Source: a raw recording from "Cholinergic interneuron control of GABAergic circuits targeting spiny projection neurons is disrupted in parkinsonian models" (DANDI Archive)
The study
Cholinergic interneurons release acetylcholine in the striatum, where it acts on GABAergic interneurons that regulate spiny projection neurons. The authors compare this circuit in control and Parkinson's-model mice.

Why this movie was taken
It is one of many repeated trials measuring electrically evoked acetylcholine release in control and model mice; it was not picked for what it shows and may be uneventful. This is a control mouse (male, C57BL/6; mouse 1, slice 1, field 3, trial 1). A live 280 µm sagittal slice was imaged by two-photon microscopy (920 nm). GRAB-ACh3.0 is a membrane sensor that brightens on binding extracellular acetylcholine. Left: fluorescence, fixed contrast. Right: dF/F against the 3 s before the pulse, from -20% (black) to +150% (white). The field is a disc 50 µm across; black corners and central dot are unscanned. The clip runs 0 to 12.23 s in 239 frames, about 0.05 s apart. A single electrical pulse is logged at 4.95 s, from a bipolar electrode outside the field. Frames are smoothed over three frames and in space; fine flicker is photon noise. Motion and bleaching are uncorrected. No structures are labelled, and any drug in this trial is not stated.

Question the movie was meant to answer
Does sensor fluorescence change around the electrical pulse in this control field, and if so when, where, how much and for how long?

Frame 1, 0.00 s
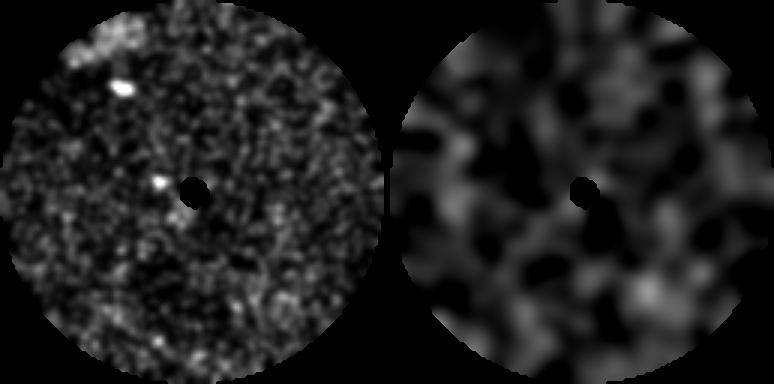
This slice of mouse striatum is at rest, about five seconds before the pulse. Cholinergic interneurons are only a percent or two of striatal neurons, but their axons branch so densely that a 50 µm field should contain many release sites, though none is labelled here. In other slice work these cells fire spontaneously at a few hertz, acetylcholinesterase clears acetylcholine quickly, and muscarinic autoreceptors restrain further release. The transmitter acts on nicotinic receptors of some GABAergic interneurons, which in turn inhibit spiny projection neurons.

GRAB-ACh3.0, built on a muscarinic receptor, reports acetylcholine reaching the outer face of the membranes that carry it. The single pulse should excite cholinergic axons directly and test how much they release and how fast it is cleared.

For now the sensor-bearing neuropil gives a dim, grainy signal, and dF/F is a low, patchy mottle without a coherent focus, as expected from photon noise around baseline. That does not mean acetylcholine is absent, because any tonic level is folded into the baseline. The few compact bright spots and the brighter patch at the field edge do not stand out in dF/F, so they are probably autofluorescent material or dense sensor expression rather than active release.

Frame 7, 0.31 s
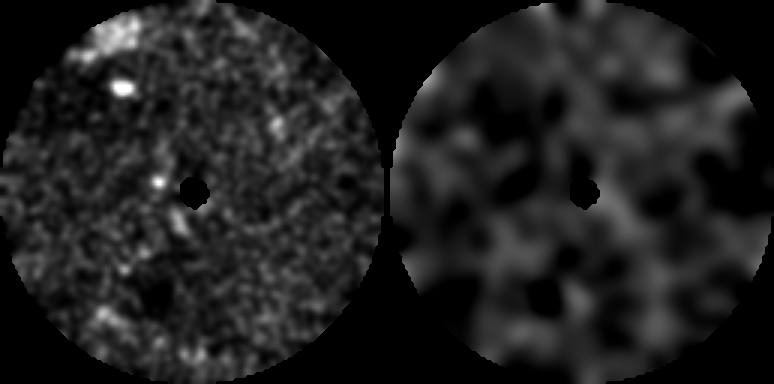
The slice remains at rest, and no acetylcholine release stands out over these 0.3 s. The dF/F patches, including a faint streak beside the unscanned centre, rearrange within one or two tenths of a second and do not build at any site. In other work GRAB-ACh3.0 responds within about a tenth of a second but lets go of acetylcholine more slowly, so a sizeable local release should brighten quickly and then fade over several frames in the same place. This flicker looks more like photon noise, although small spontaneous releases from tonically firing interneurons could be hidden in it.

The compact bright spots and the edge patch keep their positions, so the tissue is holding still. The field also sits near zero dF/F although the reference window has not yet begun, which suggests no large fluorescence drift between now and then.

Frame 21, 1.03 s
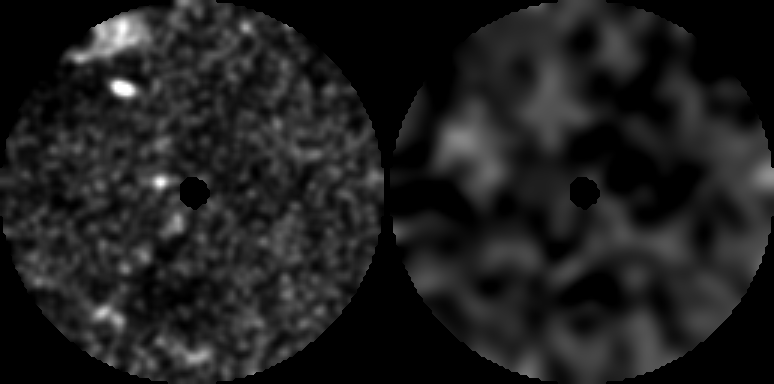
The slice is still at rest nearly four seconds before the pulse, and no clear acetylcholine release has occurred. The one candidate is a patch of neuropil about 5 to 8 µm across, midway between the unscanned centre and the field edge below the brightest compact spot. Its dF/F climbs from about 10% at 0.87 s to about 50% at 1.03 s, and the dim neuropil there brightens slightly in raw fluorescence too.

A tonically firing cholinergic interneuron could release acetylcholine locally like this. However, a sudden release should brighten the sensor fastest at the start, not build over three or four frames, and three-frame smoothing spreads noise over that long. Across thousands of independent patches and moments, photon noise alone should produce about one this strong, most readily where baseline fluorescence is dim, so noise is the simpler reading unless the patch now fades in place. The field as a whole does not brighten, so there is no sign of interneurons releasing together across it.

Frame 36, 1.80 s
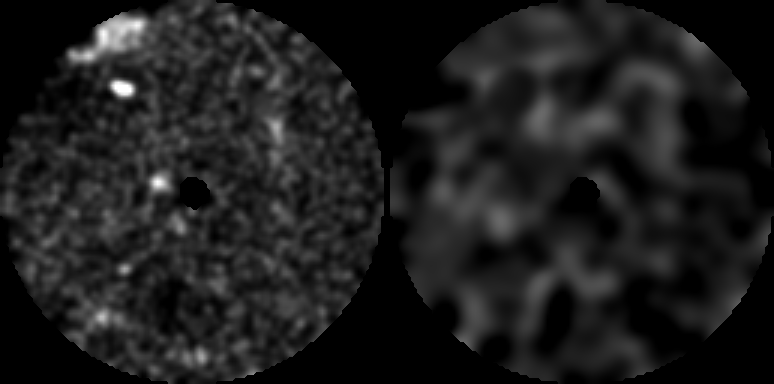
The slice is still at rest, and the candidate release at 1.03 s does not hold up. That patch of neuropil had largely lost its elevated dF/F by 1.13 s and showed no decay in place, whereas GRAB-ACh3.0 should let go of acetylcholine more gradually. A weaker patch near the same site at 1.54 s is offset and also fades within about a tenth of a second, so photon noise remains the simpler reading, though small spontaneous releases cannot be excluded.

The sensor does outline some anatomy. A faint beaded line running from beside the unscanned centre toward the lower compact spots reappears in several frames, probably a thin sensor-bearing process. The dim area next to it, roughly 8 µm across, may be a cell body whose interior lacks the membrane sensor.

At 1.80 s a short streak on the opposite side of the centre brightens slightly in both fluorescence and dF/F, but one frame cannot separate release from noise.

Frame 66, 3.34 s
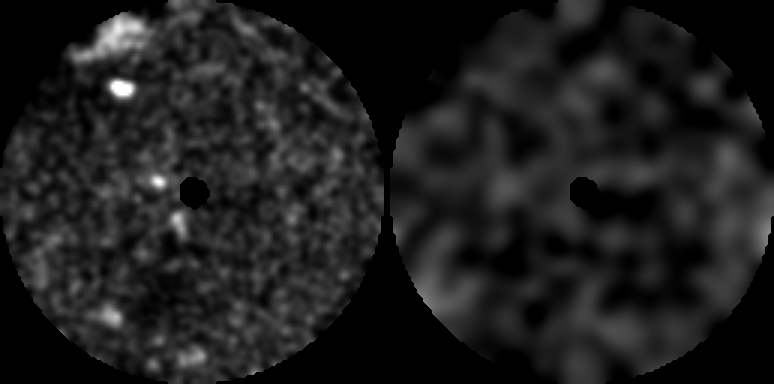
The slice stays at rest, and no acetylcholine release stands out from the noise over these 1.5 s. Faint dF/F patches change place between the sampled moments, 0.26 s apart, and none brightens and then decays in one spot. Releases shorter than that gap could be missed. The streak that brightened at 1.80 s has no lasting dF/F rise, yet weak fluorescence recurs near it at 2.06 and 2.31 s, so it is probably a faint sensor-bearing process seen through photon noise.

The beaded process beside the unscanned centre is clear again at 2.83 s, and the dim area next to it persists, which supports the reading of a cell body lacking sensor inside.

The reference window began at 1.95 s, so a near-zero average is now partly built in and cannot reveal tonic acetylcholine. It does show that interneurons are not releasing together strongly enough to lift the field, leaving a steady baseline for the pulse.

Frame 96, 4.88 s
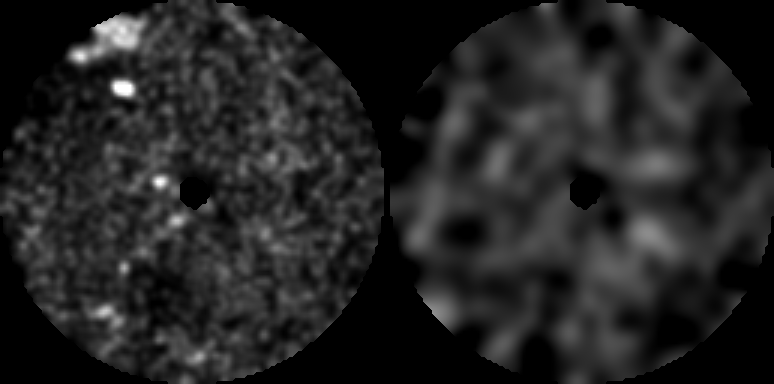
The slice stays at rest through 4.83 s, with faint dF/F patches that change place and never decay at one site, so the cholinergic interneurons still show no coordinated release. At 4.88 s the neuropil brightens by about 10% on average, roughly six times the usual frame-to-frame scatter. The lift is about 20% at 6 to 14 µm from the field centre and absent at the rim, with the strongest patch just beside the unscanned centre.

This frame is labelled 0.07 s before the pulse, so acetylcholine evoked by the pulse cannot strictly be present yet. Smoothing over three frames mixes in the next one, which spans the logged pulse, so the lift is best read as the leaked start of the evoked response. Its central bias need not mean that release begins there: other fields of this study brighten centre-first as well, which suggests a scan running from rim to centre, so that the centre is sampled later in each frame.

The beaded process and the dim area beside it are clear again, and the tissue has not shifted.

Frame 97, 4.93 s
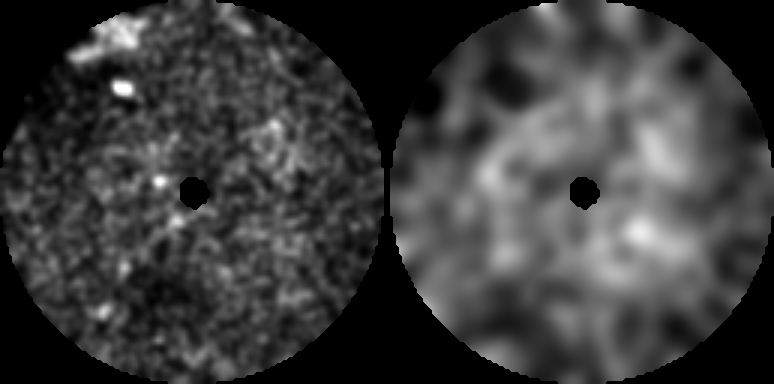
Acetylcholine is now rising across the neuropil, almost certainly because the pulse has fired cholinergic axons and many of their release sites have emptied together. Within one frame the field average climbs from about 10% to 45% above baseline. Neuropil 6 to 14 µm from the centre gains about 70%, against about 25% near the rim. That gradient probably reflects when each part was scanned, because the rim is apparently sampled before the centre and the pulse falls within this frame; it is not evidence that release spreads outward. The patch beside the unscanned centre that led at 4.88 s is now near 110%, so that earlier lift was the leaked start of the response. The label precedes the pulse by 0.02 s, but three-frame smoothing and the frame's own duration blur the exact onset.

The brightest compact spot and the edge patch stay put and show little or no dF/F gain, which argues against tissue movement and supports autofluorescence. The supposed cell body gains about as much as the field, so dimness there does not mean an absence of responding membrane. A brief stimulus artefact would vanish next frame, whereas bound acetylcholine should persist.

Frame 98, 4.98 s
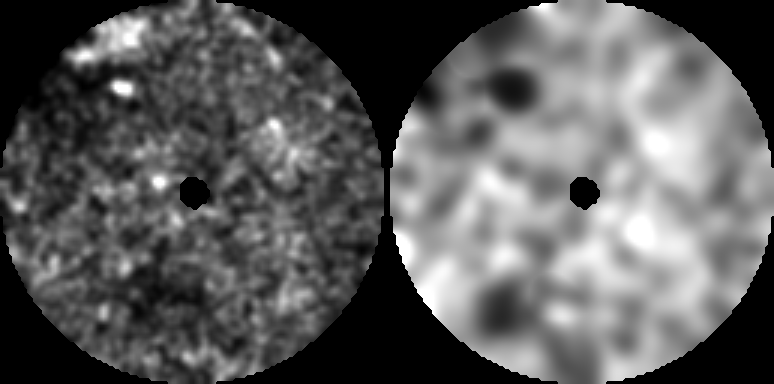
Evoked acetylcholine is still building on the neuropil, as expected when one pulse fires many cholinergic axons and the sensor binds transmitter faster than it is cleared. Average dF/F nearly doubles in one frame, from about 45% to 86%. Two leading patches beside and above the unscanned centre touch the +150% display ceiling, so their exact peaks are hidden. The rim is catching up, at about 73% against 100 to 110% nearer the centre. Part of that lag is the order of scanning, so neither simultaneous release nor a travelling front can be judged within a frame or two.

Raw neuropil brightens too. Because smoothing can spread a one-frame artefact over three frames, the continued growth favours bound acetylcholine but does not prove it.

The brightest compact spot and a lower one stand out as dark holes in dF/F, strengthening the autofluorescence reading. The dim area beside the lower spot roughly doubles like the rest of the field, though its absolute gain is about half as large. That suits a cell body or other sparse patch carrying less sensor, with responding membrane in it or just above and below it.

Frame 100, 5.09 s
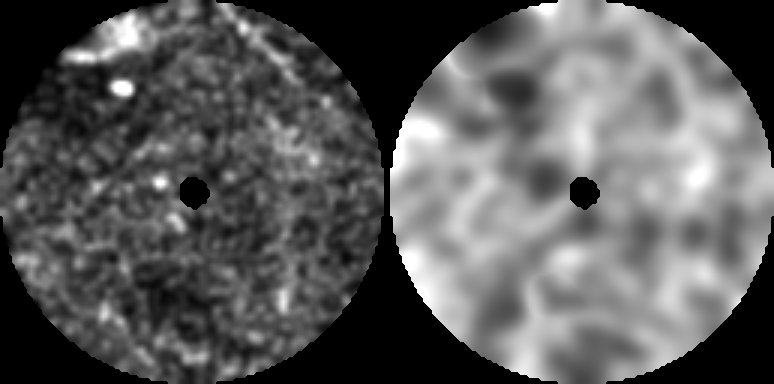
Acetylcholine release has passed its steep phase, and the sensor signal peaks and turns down, as expected after a single pulse once terminals stop releasing and acetylcholinesterase and diffusion remove transmitter. Average dF/F reaches about 95% at 5.04 s and falls to about 83% at 5.09 s. Allowing for the three-frame smoothing, the true peak falls at 4.98 to 5.04 s, within about a tenth of a second of the pulse. Signal this strong at 5.09 s outlasts what smoothing would carry from a one-frame stimulus artefact, making bound acetylcholine the much better reading.

The patch beside the unscanned centre falls from the ceiling towards the field level by 5.04 s and below it by 5.09 s, while neuropil along the rim stays high. Photon noise contributed to that patch, and the centre, scanned later in each frame, should also be the first to show the decline.

A thin straight process near the field edge now stands out about three times as strongly from its surroundings as before the pulse. It was already faintly present, so it is probably a neurite with dense membrane sensor that is binding acetylcholine. The compact spot beside the centre gains little, again suggesting autofluorescence.

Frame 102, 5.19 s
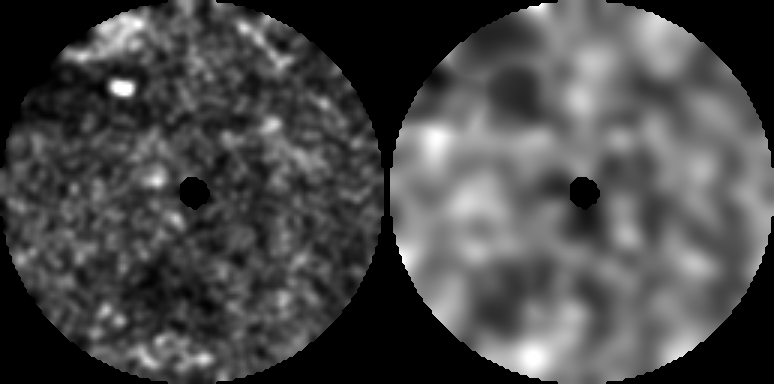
Acetylcholine is now being cleared faster than it is released, and sensor molecules are letting go of it across the neuropil. Average dF/F slips to about 70% at 5.14 s and 58% by 5.19 s, nearly a third below its 5.09 s level yet still well above baseline. Esterase breakdown and diffusion probably drive this. The sensor unbinds with a lag, so free acetylcholine may have fallen sooner.

The decline is broad but uneven. Neuropil next to the unscanned centre is lowest, partly because it is scanned later in each frame and partly because the unresponsive compact spot sits there. Patches near the lower edge and along one side stay well above their surroundings. Photon noise over dim baseline and shared smoothing contribute, so this alone does not establish release hotspots, but slower local clearance or denser release is possible.

The thin process near the edge remains clearly brighter than before the pulse, as expected while its sensor still holds acetylcholine. The brightest compact spot keeps its place and low gain, and no structure shifts, so tissue movement does not explain the fall.

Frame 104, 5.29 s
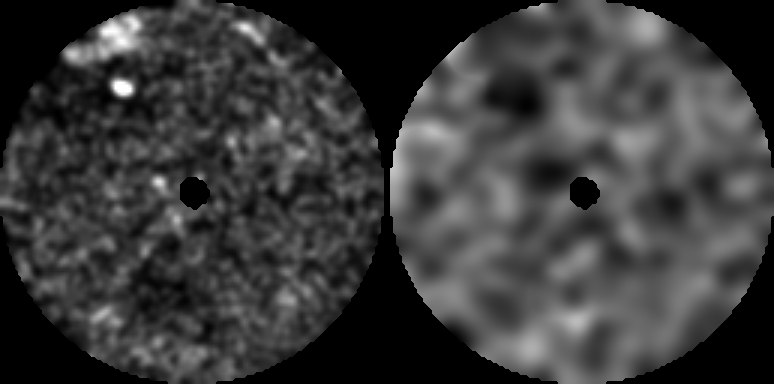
Acetylcholine keeps unbinding from the sensor as the neuropil clears the evoked pulse, with no sign of a second release. Average dF/F falls at both steps, from about 58% to 48% and then 40% by 5.29 s, and raw neuropil dims with it. The signal passes half its peak at about 5.24 s, 0.2 s after the peak and 0.3 s after the pulse. In other striatal slices, a drug that inhibits acetylcholinesterase prolonged evoked GRAB-ACh3.0 transients (PMC13449880), so a decline like this probably follows esterase clearance at least in part. Sensor unbinding may add a lag, so free acetylcholine could already be lower.

The neuropil patches that stayed high at 5.19 s, near the lower edge and along one side, fade together with the rest but are still moderately raised. They follow the field's time course rather than forming separate, later releases.

The brightest compact spot and the one beside the unscanned centre lie near or slightly below baseline in dF/F. Autofluorescence would explain their missing response, and dips this small are within photon noise.

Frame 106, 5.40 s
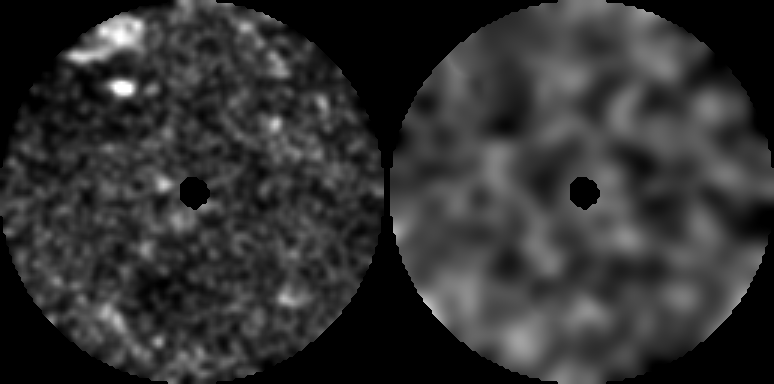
The neuropil is still clearing the evoked acetylcholine, and the sensor is shedding what it bound, with no sign of renewed release. Average dF/F falls at both steps, from about 40% to 34% and then 28% by 5.40 s, while raw neuropil dims slightly. Each step is now smaller than those just after the peak, as expected if the loss is proportional to what remains bound. Sensor unbinding, esterase breakdown and diffusion could all shape that tail, and this trace cannot separate them.

The side patch that outlasted its surroundings is back at the field level by 5.34 to 5.40 s. Neuropil near the lower edge keeps a modest elevation in about the same place, which could be slower local clearance, but dim baseline and shared smoothing are equally plausible.

The dark holes at the compact spots become less distinct mainly because surrounding neuropil falls toward them, again fitting autofluorescence. The edge patch and the beaded process flicker by no more than photon noise predicts, so the tissue is holding still.

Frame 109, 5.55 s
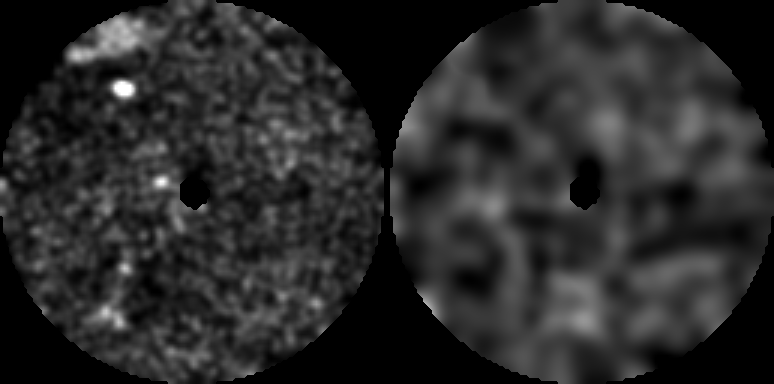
The neuropil is in the slow tail of the evoked transient. Sensor molecules are still shedding acetylcholine, with no sign of another release. Average dF/F drifts from about 28% to 17% by 5.55 s, in steps that are now only slightly larger than the flicker. The sensor has thus lost more than four fifths of its peak within about 0.6 s of the pulse, but has not reached baseline. Free acetylcholine is probably lower still, because esterase acts quickly and the sensor may let go with a lag. A little residual transmitter or restarting tonic release could add to the tail.

The neuropil near the lower edge is now little above the field average, and faint patches appear in different places as noise would produce, so any slower local clearance there has ended or is too small to see. The thin process near the opposite edge has lost nearly all the extra brightness it gained after the pulse and is returning to its faint resting contrast. It follows the neuropil down, which fits acetylcholine unbinding from its sensor.

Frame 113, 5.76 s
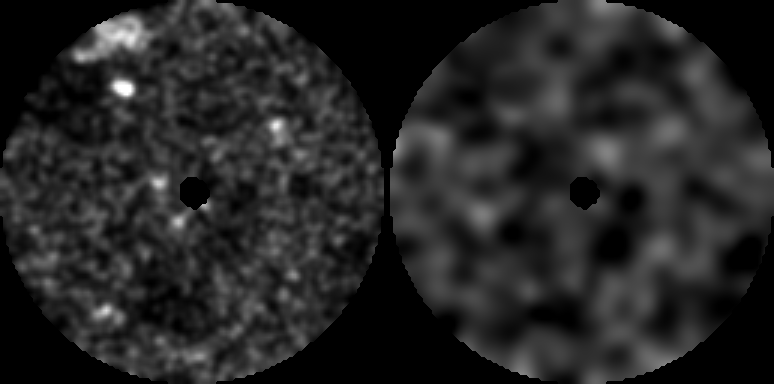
The neuropil is nearing the end of the evoked transient: the sensor holds only a little acetylcholine, and no second release lifts the field. Average dF/F eases from about 15% to 11% by 5.76 s, with below-baseline patches reappearing among the elevated ones. This slow loss fits the last bound sensor letting go, but residual transmitter or resumed tonic firing cannot be excluded. The field is still well above its resting scatter of about 2%.

Neuropil near the lower edge falls to the field level by 5.65 to 5.70 s. A modest patch just above the unscanned centre lasts throughout; shared smoothing and noise could account for it.

A compact spot about 2 µm across on the far side of the centre brightens by 5.76 s. It is not new: a faint sensor-bearing structure lies there throughout and brightened with the neuropil after the pulse. A small local release onto it is possible, but the gain is modest and builds gradually over several smoothed frames, so photon noise on an already bright structure is the simpler reading.

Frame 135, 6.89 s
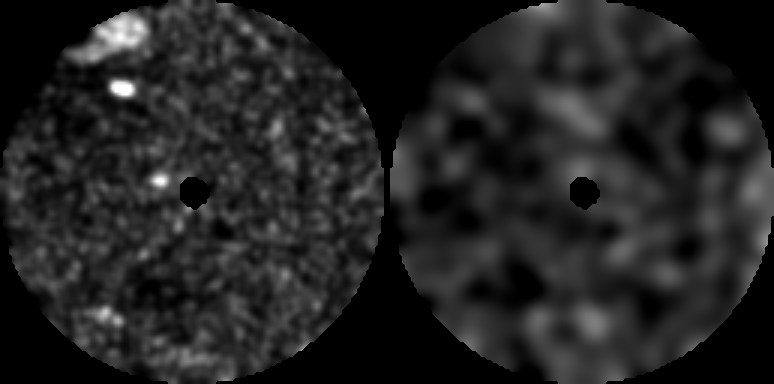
The sensor has shed most of the evoked acetylcholine, but the neuropil has not quite returned to its pre-pulse state. Average dF/F falls from about 11% at 5.76 s to about 7%, then holds near 5 to 9% through 6.89 s. That plateau is about four times the resting scatter of single frames, so it is a real offset even though no single patch shows it. The bulk of the response was over within about a second of the pulse. The remainder could be slowly cleared transmitter, renewed tonic release or slow baseline wander; this trace cannot tell them apart.

No second release lifts the field. In other work, cholinergic interneurons can pause their firing for around 0.2 s (PMC8878708). A pause deep enough to lower tonic acetylcholine might pull dF/F below baseline, but no dip appears, and the residual signal could mask a brief one.

The faint structure that brightened at 5.76 s is back to its usual brightness by 5.96 s and flickers weakly later, favouring noise over local release. Raised patches near the unscanned centre shift position rather than decay in place. The dim area persists, as does the spot beside the centre.

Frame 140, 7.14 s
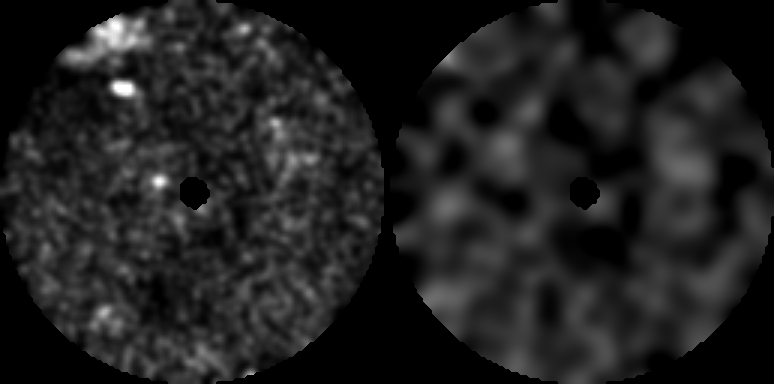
The striatal neuropil still carries a small residual signal, with no second acetylcholine release. Average dF/F is about 5%, slightly lower than before and still about three times the resting scatter of single frames. Slowly cleared transmitter, tonic release and baseline wander cannot be told apart, but nothing points to a pause in interneuron firing deep enough to pull the signal below baseline.

Neuropil at one side edge brightens in dF/F over 6.94 to 6.99 s but has lost it by 7.09 s. Smoothing alone could stretch one noisy frame that long, and the sensor should let go of a real release more gradually. Neuropil across the unscanned centre, beside the faint streak, rises to about 40% by 7.09 to 7.14 s, with a matching raw rise. Small local release is possible, but photon noise produces a few patches of this strength in every recording of this length.

The thin straight process near the upper edge is faintly visible at 6.94 to 6.99 s, at about the contrast it had before the pulse. It is thus a lasting, sensor-bearing process, and the extra brightness it gained during the evoked response has gone.

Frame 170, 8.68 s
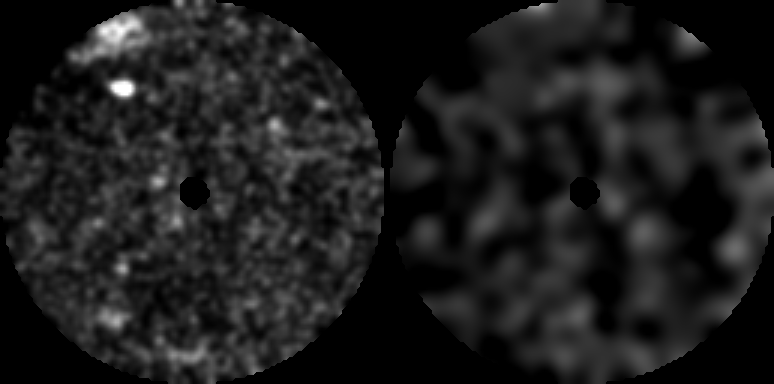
The striatal neuropil completes its return to the pre-pulse level, and the cholinergic interneurons show no second coordinated release up to 3.7 s after the pulse. Average dF/F drifts down from about 5% at 7.5 s to 3% to 4% at 8.4 s and is at or just below zero by 8.68 s. A small signal therefore outlasted the main transient by some three seconds. Sensor still shedding acetylcholine, slowly settling tonic release or baseline wander could each produce it. No sustained dip suggests a firing pause, though a weak one could be lost in this drift.

The patch across the unscanned centre at 7.14 s has only a shifted, broader counterpart at 7.40 s and is not distinct by 7.66 s, so it gives little support for local release. A stronger patch at 7.91 s, within the dim area, is absent at 8.17 s. Low baseline fluorescence there would magnify photon noise, although a brief release between the sampled moments cannot be excluded.

The beaded process is clear again at 7.91 and 8.43 s without a matching dF/F rise, while the spot beside the centre weakens at 8.68 s. These are independent flickers of fixed structures, as photon noise would give, and not a sign of acetylcholine.

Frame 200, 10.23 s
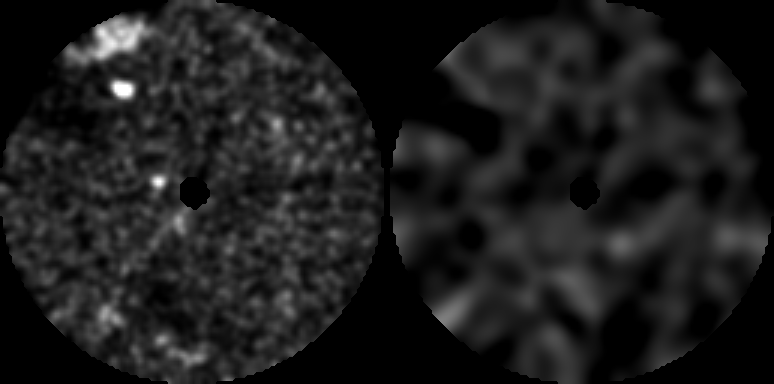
The striatal neuropil remains at its pre-pulse level, with no second coordinated acetylcholine release by 5.3 s after the pulse. Average dF/F stays within about 2% of baseline, averaging about 1% below it in raw fluorescence. A slow fluorescence loss of a few tenths of a percent per second, already suggested before the pulse, would account for that, so a lasting pause in interneuron firing need not be invoked and bleaching is slight. Because tonic acetylcholine is folded into the baseline, this shows a return to the starting state, not an absence of transmitter.

Neuropil below and across the unscanned centre shows a small raised patch in several sampled moments, but it shifts by a few micrometres and is missing at 9.46 and 9.97 s. Repeated small releases there are possible; noise over dim baseline is simpler. A broader patch at 9.97 s, between the centre and the far upper edge, has a weak raw counterpart but is largely gone by 10.23 s, too briefly sampled to call release.

The spot beside the centre and the beaded process sharpen again without matching dF/F gain, which supports photon noise, rather than acetylcholine, governing their visibility.

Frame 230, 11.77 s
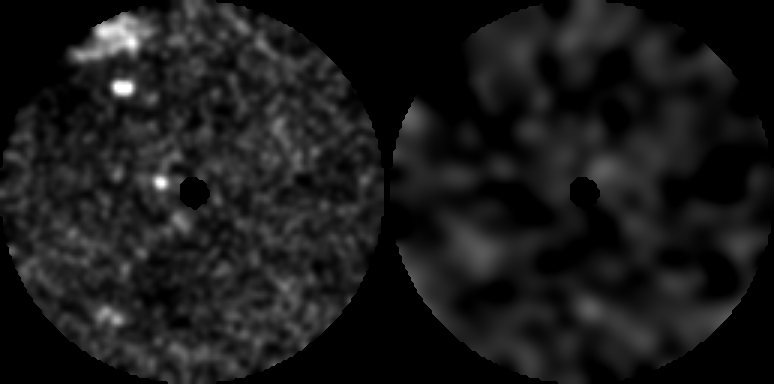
The striatal neuropil remains near its pre-pulse state, and the cholinergic interneurons show no second coordinated release up to 6.8 s after the pulse. Average dF/F over this interval is 1 to 3% below baseline, and about 4% below in the dimmest frames. The decline is gradual and continues the slow downward drift of a few tenths of a percent per second, so slight bleaching or baseline wander is more likely than a firing pause, which should recover. Single-pulse release was therefore one brief, field-wide event, with the main transient over in about a second and a small residue gone by about 3.7 s.

Patches of raised dF/F appear in different neuropil at each sampled moment. The broadest at 11.77 s, between the unscanned centre and the field edge, has no clear precursor at the same site, so noise over dim baseline is the simpler reading, though brief local release could fall between samples.

Two beads of the faint process sharpen at 10.74 s, and the one farther from the centre gains modestly in dF/F. The gain is gone by 11.00 s and is within photon noise, so it gives little support for release.

